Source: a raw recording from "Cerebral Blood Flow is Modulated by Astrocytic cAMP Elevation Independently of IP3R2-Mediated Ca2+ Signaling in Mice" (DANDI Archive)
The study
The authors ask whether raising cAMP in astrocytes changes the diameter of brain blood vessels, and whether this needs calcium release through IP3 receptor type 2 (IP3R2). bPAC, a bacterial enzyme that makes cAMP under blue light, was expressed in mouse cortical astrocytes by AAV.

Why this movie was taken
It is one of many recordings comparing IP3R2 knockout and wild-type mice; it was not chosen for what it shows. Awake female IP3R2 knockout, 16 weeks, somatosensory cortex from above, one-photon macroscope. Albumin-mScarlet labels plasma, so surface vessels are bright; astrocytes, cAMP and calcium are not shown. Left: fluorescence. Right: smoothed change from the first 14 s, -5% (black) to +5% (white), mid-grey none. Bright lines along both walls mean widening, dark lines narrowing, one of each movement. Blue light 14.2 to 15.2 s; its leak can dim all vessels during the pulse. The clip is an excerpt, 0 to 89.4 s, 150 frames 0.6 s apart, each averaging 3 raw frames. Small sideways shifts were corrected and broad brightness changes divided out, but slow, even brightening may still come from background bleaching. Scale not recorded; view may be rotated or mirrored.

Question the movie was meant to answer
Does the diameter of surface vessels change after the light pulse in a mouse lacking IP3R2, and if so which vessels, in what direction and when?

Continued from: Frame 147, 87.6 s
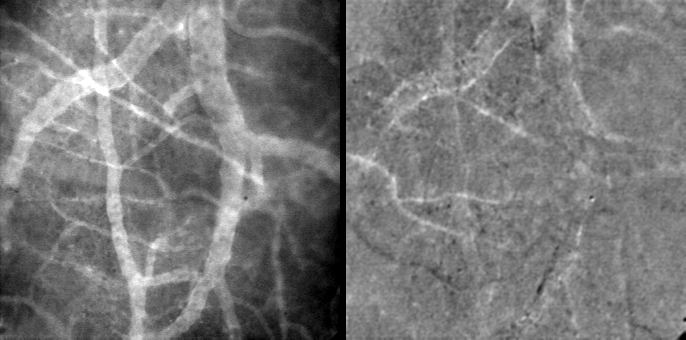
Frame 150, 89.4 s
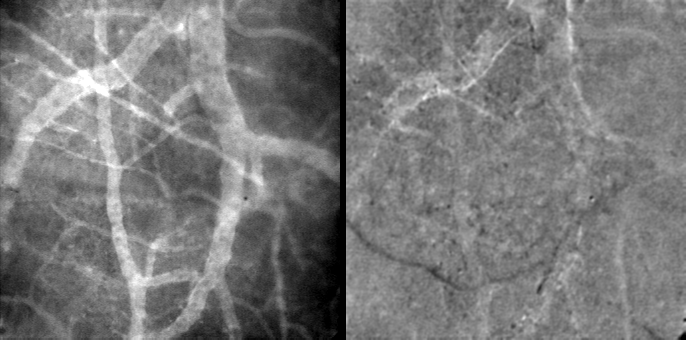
The bed ends the recording, about 74 s after the pulse, with venous drainage still alternating and the long, probable artery at its resting width. Plasma-rich blood clears from the winding vessel's stem by 88.2 s, from the straighter limb by 88.8 s and from the curved limb mostly by 89.4 s, so in this stretch the curved limb both filled and emptied later. In the lower venule, plasma-poor blood advances until, by 89.4 s, it forms one continuous dark ribbon past the artery, through the connecting branch and faintly along the lower trunk toward the wide side branch, the same route the plasma-rich ribbon took earlier.

The oblique vessel brightens along most of its course at 88.2 s, then only in stretches, so direction is unclear this time.

The wide venous branch still measures about 5% wider than before the pulse where it nears the great trunk, but its far stretch has almost returned; the wide side branch is about 2% wider and the great trunk about 3%. Passive filling is probable, though slow movement or focus drift could contribute. This recording therefore gives only one brief arterial dilation tied in time to the light, no larger than spontaneous ones, and no lasting arterial change.

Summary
In this cortex, surface arteries can change calibre actively through smooth muscle, while veins mostly follow pressure passively. Light should make bPAC raise astrocytic cAMP, but neither cAMP nor calcium is shown. The long vessel of even calibre is probably a pial artery: it widens and relaxes within seconds while the large veins barely change, and its lumen shows no passing stretches of blood. The oblique vessel is probably a venule, because blood runs along it from near the great trunk and meets a second feeder before leaving. The artery widened about 9% at 3.0 to 3.6 s, before light, then about 12% at 15.0 to 16.8 s and 13% at 31.2 to 33.6 s, each time returning within about three seconds. Smaller changes of 4 to 7% followed at 60.0, 74.4, 76.8 and 83.4 s. The cortex shifted with each large event, and the oblique vessel darkened along much of its length. The large veins widened slowly after the pulse: the wide venous branch by about 4% from roughly 26 s and 5 to 6% later, the wide side branch by about 5% from 40 s, the great trunk by 3 to 4% after 50 s. Throughout, fine vessels carried alternating plasma-rich and plasma-poor blood.

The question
Partly answered. The probable artery does widen just after the pulse, from about 15.0 s, peaking near 12% at 16.2 s and gone by about 18 s. No lasting arterial change follows. An artery also widened at about 16 s in a second recording from this mouse (about 10%) and in two wild-type recordings (about 4% and 4 to 11%), so a brief response time-locked to light is likely and does not visibly need IP3R2. It need not be cAMP: events of similar size occurred without light in every recording, the flash may startle the mouse, and blue light alone dilates surface arterioles in mice without an opsin, leaving veins unchanged (PMC5290324). In awake mice, arteries also dilate about 0.6 s after locomotion starts (PMC7556878). The slow venous widening exceeds the drift of large veins in those three recordings (under about 2%), but a second field in this mouse lacked it, so filling, displacement or focus could explain it. No-light and no-bPAC trials are needed.

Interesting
1. Plasma-rich and plasma-poor stretches pass along the lower venule, cross the artery and reappear as ribbons in the lower trunk (51.6, 76.8, 89.4 s). Venous blood may therefore run in poorly mixed streams that identify its source. I am fairly sure of the transport, less of the composition. Labelling red cells in a second colour and imaging fast would test both.

2. At the winding vessel's fork, the limbs share blood unevenly and in changing order: the curved limb takes a plasma-poor stretch first at 45.0 to 45.6 s, but the straighter limb takes plasma first at 86.4 to 87.0 s. Unmixed streams or plasma skimming fit better than one slower limb. Confidence is moderate. Two-photon line scans in both limbs would measure speed and haematocrit.

3. In the three large events, the oblique vessel darkens as the artery dilates, then clears from the great trunk onward (3.0, 16.2, 32.4 s). If it is a dural vessel it may narrow with movement, as most do in running mice (PMC4181491); displacement could mimic this. Confidence is low. Depth-resolved imaging with locomotion and pupil recording would separate these.

